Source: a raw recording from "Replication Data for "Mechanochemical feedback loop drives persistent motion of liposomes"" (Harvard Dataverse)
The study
A cell-free reconstitution with no living cells. Purified E. coli MinD, an ATPase that binds membranes with ATP, and MinE, which stimulates its ATP hydrolysis and release, are combined with cell-sized liposomes on a negatively charged supported lipid bilayer and imaged by confocal microscopy. The authors study how the Min proteins and the liposomes affect each other.

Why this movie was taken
It is one of many recordings varying buffer salts, lipid phase separation and the position of MinE's tag; here MinE-His, 0 mM MgCl2, 100 mM KCl. The paper's default is 2.5 µM MinD, 5 µM MinE and 2.5 mM Mg-ATP; whether this run used exactly these is not stated. Panels: top left MinE (green), top right MinD (magenta), bottom left lipid dye (red; by default in both bilayer and liposomes), bottom right merge, in which red may be omitted. Channel identities are inferred. Each frame is a tilted 3D rendering of one z-stack, about 35 x 35 x 12 µm (ticks 3.8 µm), with no single µm/pixel. 31 frames, 171 s apart, 0 to 85.5 min (printed clock). Time of protein addition is unknown, so time 0 may not be the start of the reaction. Changes faster than the frame interval are not resolved.

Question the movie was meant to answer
How are MinD and MinE distributed on the bilayer and the liposomes in this buffer, and do the liposomes' position or shape change over time?

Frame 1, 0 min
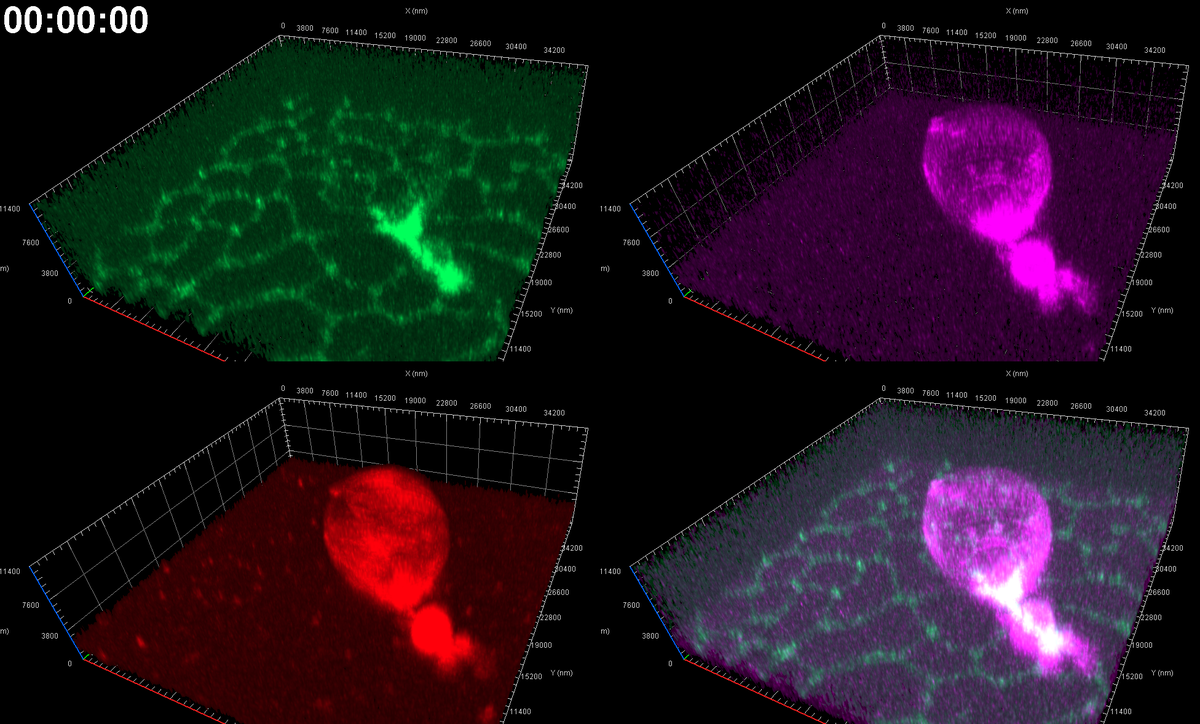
This is a purified MinDE reaction on two kinds of membrane: a flat, negatively charged bilayer and a cell-sized liposome resting on it. MinD dimerizes with ATP and inserts amphipathic helices into anionic lipid, where it recruits more MinD and MinE. MinE triggers hydrolysis and MinD detaches, exchanges nucleotide in solution and rebinds. In E. coli this cycle makes pole-to-pole oscillations; on flat bilayers it makes travelling waves or nearly stationary labyrinths, spots and meshes (PMC8175580), and MinE-His favours stationary patterns when MinD is abundant (PMC8155659). The experiment asks how the proteins divide between the two membranes in this buffer, and whether their activity moves or deforms the liposome.

The reaction is already patterned. MinE lies along a mesh of thin lines with brighter nodes, enclosing depleted compartments several micrometres wide. MinD shows no clear matching mesh at this display scale, so it may be spread more evenly or be too dim beside the liposome. The liposome is pear-shaped, roughly 11–12 µm across, and tapers toward a smaller vesicle and irregular lipid; its crown may extend above the imaged stack. MinE concentrates at this base and along the attached lipid, with little on the visible upper wall, whereas MinD signal covers both. MinD follows the liposome's outline but only loosely its lipid-dye texture, so crosstalk from the dye is unlikely to account for most of it. In another recording in this buffer, MinD likewise rims liposomes and leaves the dye-filled lumen dark. One frame cannot show whether the mesh is stationary or what shaped the liposome.

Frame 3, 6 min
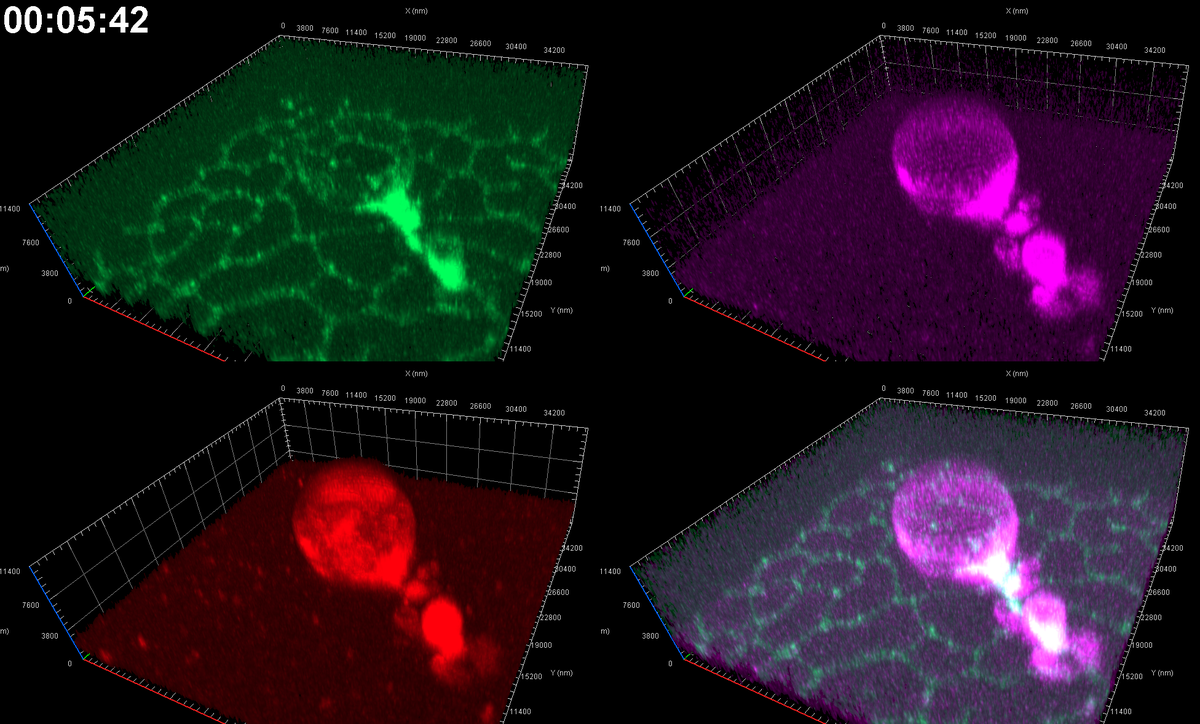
The liposome is moving across the bilayer and becoming rounder. Its body shifts roughly 3 µm away from the attached small vesicle, at a similar pace in both halves of the interval (about 0.6 µm per minute), while its pear-like taper shortens. The small vesicle moves less than 1 µm, and lipid between the two separates into several small vesicles, so the link has stretched or rearranged.

The MinE mesh keeps largely the same lines and nodes while the liposome moves. This rules out simple sample drift and suggests a quasi-stationary pattern, which individual proteins could maintain by continual binding and release. MinE remains concentrated at the liposome's trailing base and along the link, with little on the leading side.

That asymmetry could drive movement, if ATP-fuelled Min turnover makes adhesion or membrane tension unequal across the liposome. Relaxation of the lipid link, or flow, could also move and round it. This interval cannot separate these causes.

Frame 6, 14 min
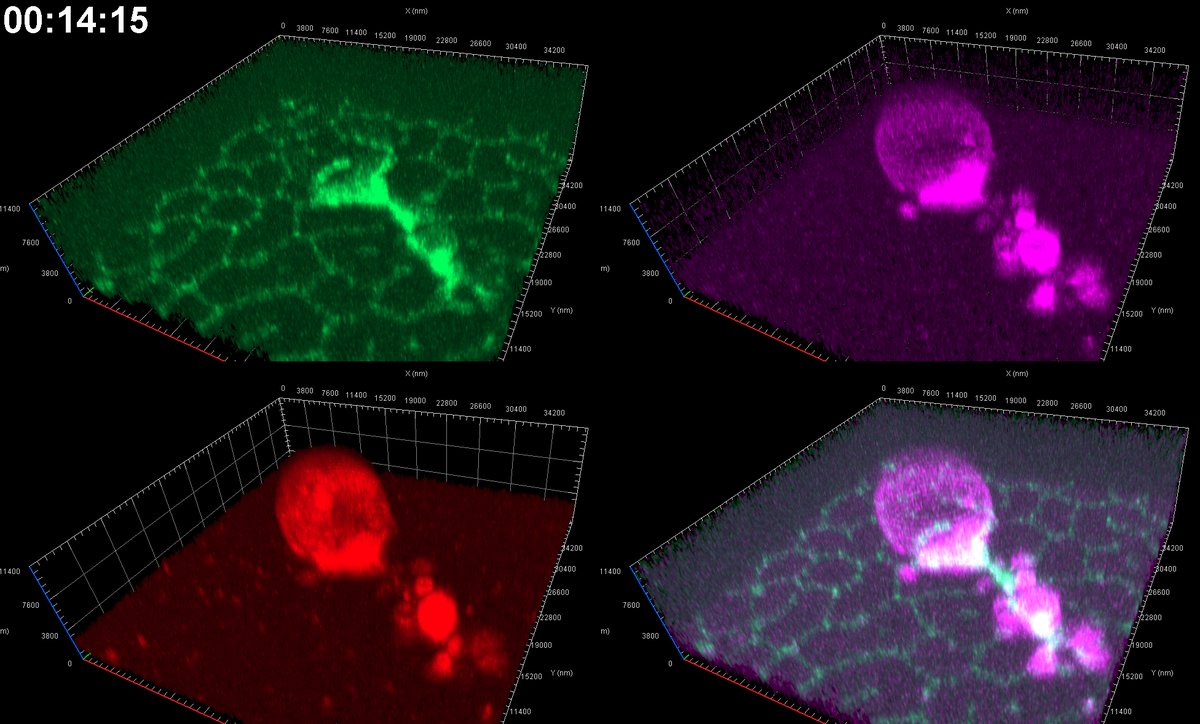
The liposome is developing a distinct base where it meets the bilayer, and MinE reorganizes with it. An isolated MinE patch appears near the leading side of the base by 9 min, and by 11 min a curved band joins it to the trailing-side patch. At 14 min MinE outlines a partial loop around the base. The lower liposome has narrowed into a short, broad pedestal bright in lipid dye and MinD signal, and a small vesicle now sits separate from its edge. MinDE enrichment probably alters adhesion or curvature there, though lipid accumulating at the base could instead provide more binding sites.

The liposome advances about 3 µm, at roughly 0.4 µm per minute and so more slowly than before. The largest small vesicle shifts the same way by about 1–1.5 µm, so the distance between the two grows by only about 2 µm. The lipid gap behind the liposome still widens, yet a MinE strand spans it. That strand therefore probably lies on the bilayer or on a very thin tether, which weakens the case for a thick lipid link pulling the body. The surrounding mesh keeps most of its lines, supporting a quasi-stationary pattern.

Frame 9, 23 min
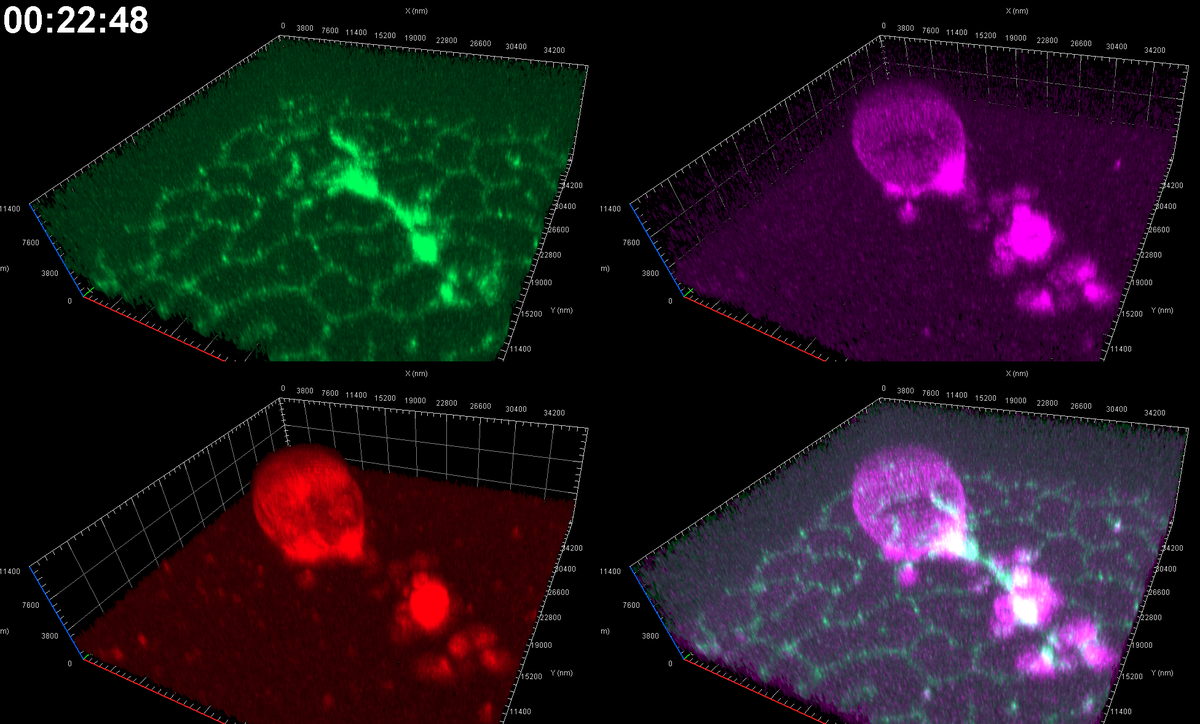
The liposome keeps moving away from the small vesicles, roughly 3 µm at a fairly steady pace, while its contact region is remodelled. The loop of MinE around its base does not persist. By 20 min its leading portion has broken into short strands, leaving a compact trailing patch with one arm along the far edge. The broad pedestal rich in lipid dye and MinD signal survives until about 20 min, with MinD brightest at its rear, then retracts mainly into a narrow foot at the trailing corner. This probably means contact is being lost or redistributed under the front and retained at the rear, where bound MinDE could be strengthening adhesion or stabilizing curved membrane.

The largest small vesicle keeps following, by about another 1.5 µm, and separates from smaller neighbours, as the MinE strand still joins it to the foot. A thin tether may couple them, or the same Min gradient or flow may move both. Tension in such a tether would pull the liposome back, so it could drag the vesicle along but cannot drive the liposome forward. The mesh again stays largely in place.

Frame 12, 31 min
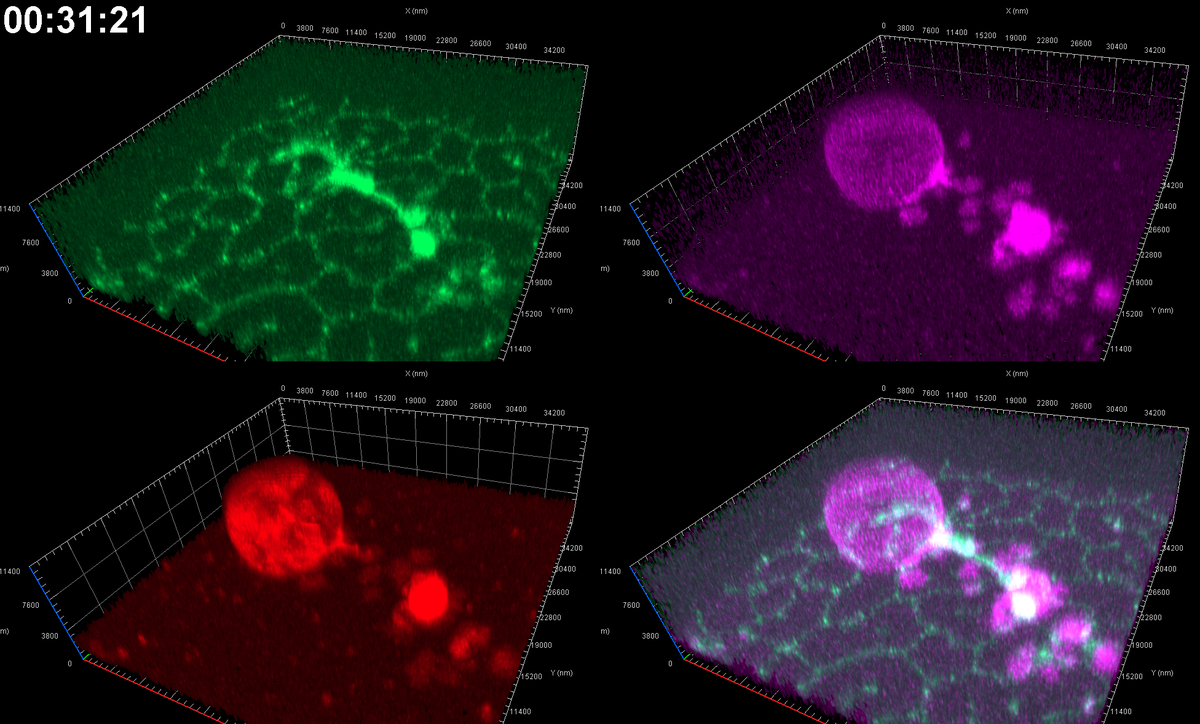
The liposome turns as it draws away from its rear anchor, while its lower membrane rounds up. Its body advances about another 3 µm, mostly before 28 min, but now mainly sideways, so its distance from the small vesicles barely changes. The foot hardly moves and is drawn into a narrow, tapered tail. This suggests local adhesion or a lipid connection holds the foot; MinDE could stabilize that neck, and tension in the tail could be slowing or deflecting the body. The flattened base seen at 23 min gives way to a nearly spherical outline, so broad contact has probably shrunk, although the body may hide some of it.

MinE stays concentrated at the foot and along the strand, while its arm becomes an arch along the far edge of the liposome by 28 min. After the turn this is the trailing side, so MinE remains mostly behind the body. The single viewing angle leaves open whether the arch lies on the bilayer or on the liposome's lower rear wall. A trailing MinE zone could push or release the liposome from behind, or simply be left where the membrane last made contact. In another recording in this buffer, MinE also gathers along the trailing edge of a moving liposome.

The largest small vesicle nearly stops following, so any coupling was not sustained. The mesh largely persists, though MinE patches among the smaller, rearranging vesicles become more diffuse.

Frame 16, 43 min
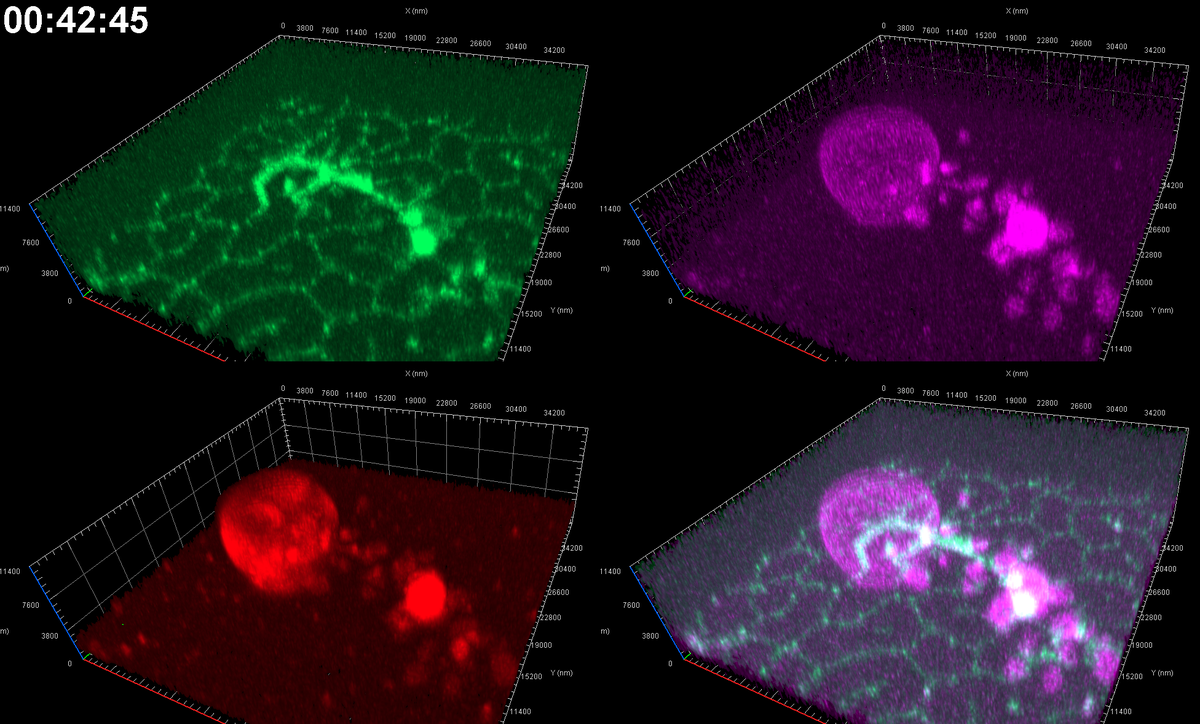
The liposome loses its rear tail and slows, then begins to speed up again. The lipid- and MinD-bright tail thins by 34 min and is gone as a continuous cone by 37 min. A compact patch bright in MinD and lipid dye stays on the rear wall and small vesicles remain beside it, so the tail probably partly retracted into the body and partly broke into beads. The body moves only about 2 µm sideways in the whole interval: roughly 0.12 µm per minute at first, rising to about 0.25 by 43 min. It makes no sudden spring forward, but a gain in speed after the tail goes is what release of a weak, dissipative restraint would look like. Tail tension therefore remains a possible brake, as do adhesion and drag.

MinE's arch extends into a hooked band by 34 min and brightens, while the compact patch at the former foot becomes less dominant. The band runs along the liposome's trailing side rather than under its centre. It may mark the rear contact rim, where MinDE could bind both membranes or favour local curvature. The MinE strand survives loss of the lipid tail, though thinner, and small vesicles still line it. It may coat the bilayer alone or a thin lipid tether lying there. The surrounding mesh largely persists, so MinE remodelling is strongest near the liposome.

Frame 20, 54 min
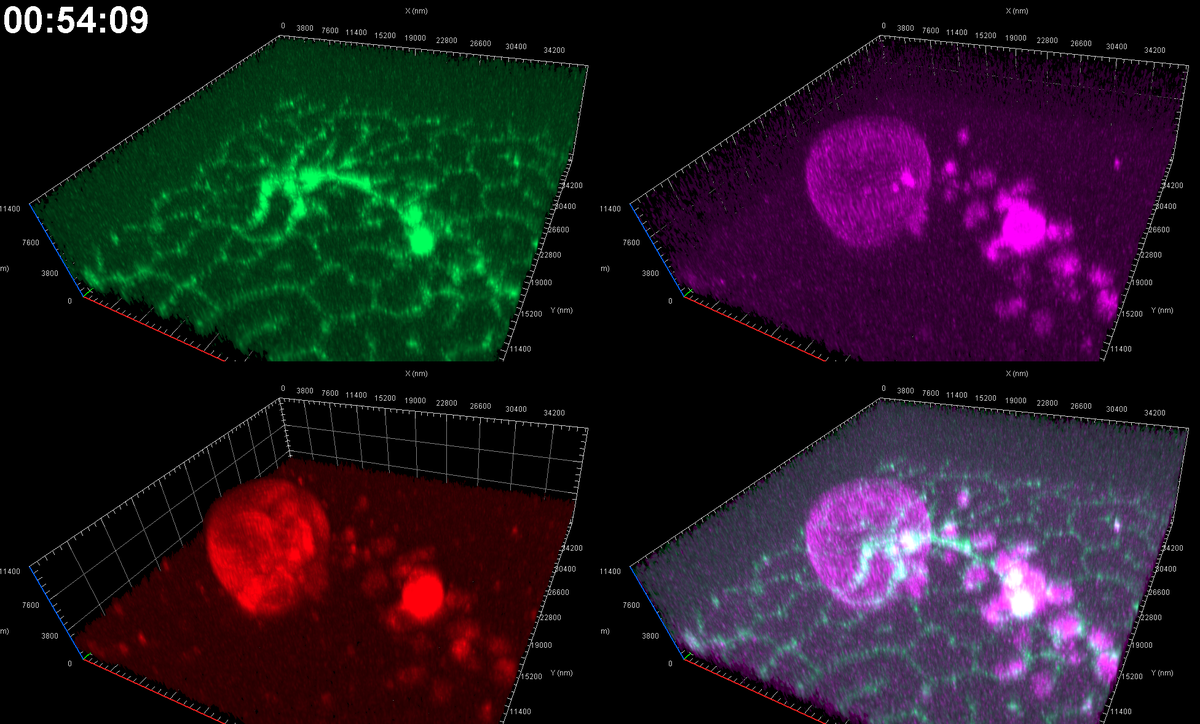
The liposome speeds up along its sideways course, covers about 2.5 µm by 51 min, and then stops abruptly. As it moves it becomes slightly elongated, with a lower tip drawn out toward its heading, as if the leading membrane were pulled or adhering while the rest follows. MinE rearranges behind and under it. The single hooked band breaks up: its arch shrinks to a compact patch where the strand meets the liposome, and separate arms reach toward the leading side. By 54 min, with the body already stationary, a thin curve of MinE joins the arms near the lower edge. MinE's advance could help fix the liposome in place, or merely follow its shifting contact; the order alone does not decide.

Folded or internal lipid structures grow more distinct. Most lack MinD signal, consistent with vesicles or folds sealed inside the lumen where the added proteins cannot reach. The compact spots near the rear carry MinD as well and are probably remnants of the former foot on the outer membrane.

Fine MinE lines fan out on the side being vacated, roughly where the arch had lain. They could be the bilayer mesh re-forming. They could also mark thin lipid strands left behind: in another recording in this buffer, trailing MinE lines coincide with faint lipid tethers. No such tether is resolved under the fan here. Elsewhere the mesh persists with gradual bending and rejoining of lines, so it is slowly remodelled rather than frozen.

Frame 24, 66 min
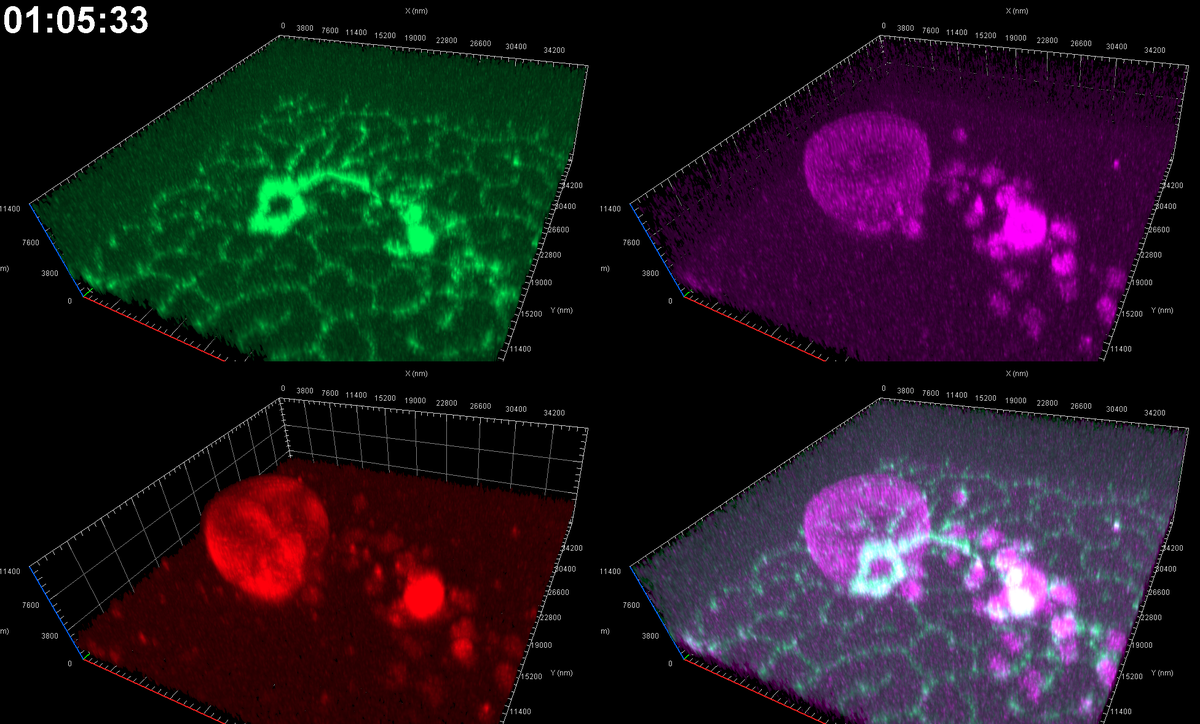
The liposome stays halted and relaxes its shape while MinE closes into a ring near its base. The drawn-out lower tip withdraws, so the body's centre recoils by about 1–1.5 µm while its side edges barely move; this is consistent with narrowing contact or relaxing membrane tension. By 60 min the separate MinE arms and the thin curve between them have joined into a loop. By 66 min the loop is a thicker, brighter ring, just under 5 µm across at mid-line and much narrower than the liposome.

The ring sits within the liposome's outline, slightly toward the side it came from. It probably traces the rim of a small contact zone, where MinDE could bind both membranes or favour the local curvature. It could instead be a bilayer mesh compartment reshaped by the liposome's shadowing of protein exchange. Because the body had already stopped, completion of the ring cannot be what halted it, though the forming arms may have contributed. The internal lipid folds become less distinct.

By 66 min the MinE strand has a gap near the small vesicle, yet the liposome does not jump away, further weakening the case for a load-bearing tether. The surrounding mesh persists with local rejoining.

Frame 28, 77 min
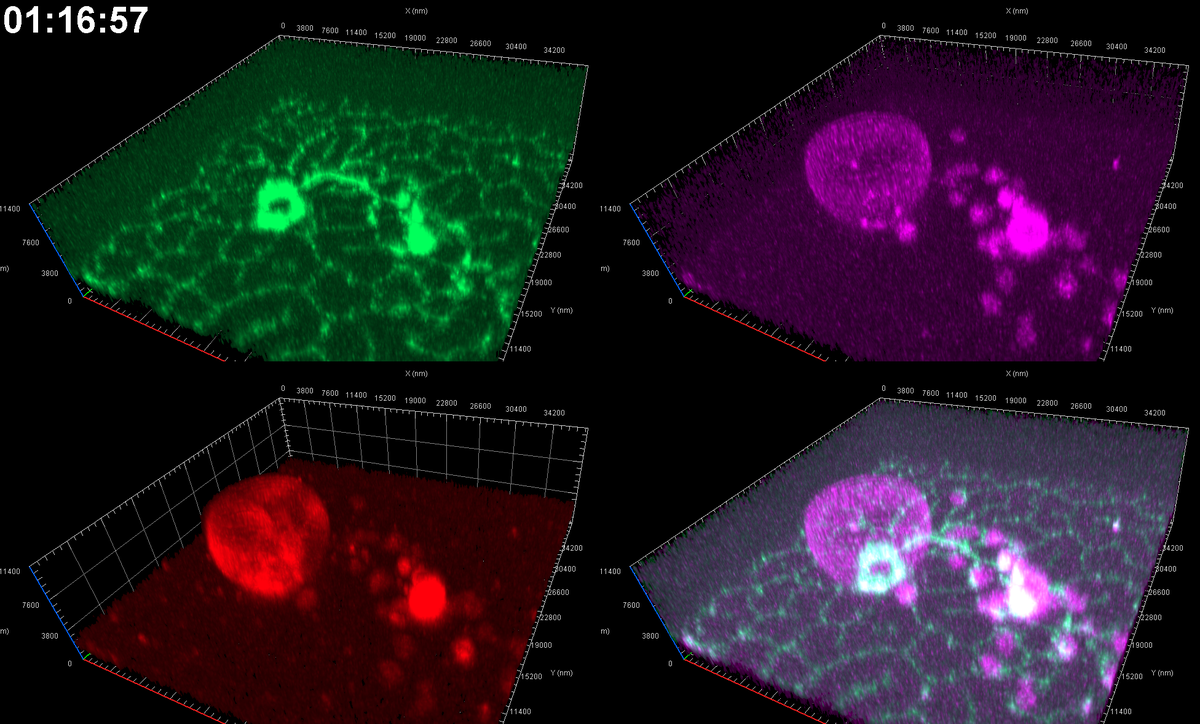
The liposome has settled over a small, persistent MinE-rich site. Its body shifts by only about 0.3 µm, while the ring near its base becomes rounder and tightens: its pointed extension shrinks, its mid-line narrows from nearly 5 to about 4.4 µm, and its opening shrinks by more than half without closing. MinD signal appears as a few bright beads within the ring, which suggests MinD is locally enriched at the same site. If the ring marks a contact rim, the rim is probably relaxing toward an even outline under line tension or a balanced MinDE adhesion or curvature preference. This tightening follows the halt, so it may stabilize the resting position rather than cause it. Small vesicles stay at the liposome's edge.

MinE turnover has not visibly stopped rearranging the bilayer pattern. Mesh lines still bend and rejoin, and the strand dims slightly while faint MinE partly bridges its earlier gap. That remodelling without liposome movement suggests mesh rearrangement alone does not propel it. Bright MinD- and MinE-channel objects at 74 min lack matching lipid signal and vanish by the next frame, so they are probably passing aggregates; they also show that strong MinD signal can occur without lipid dye.

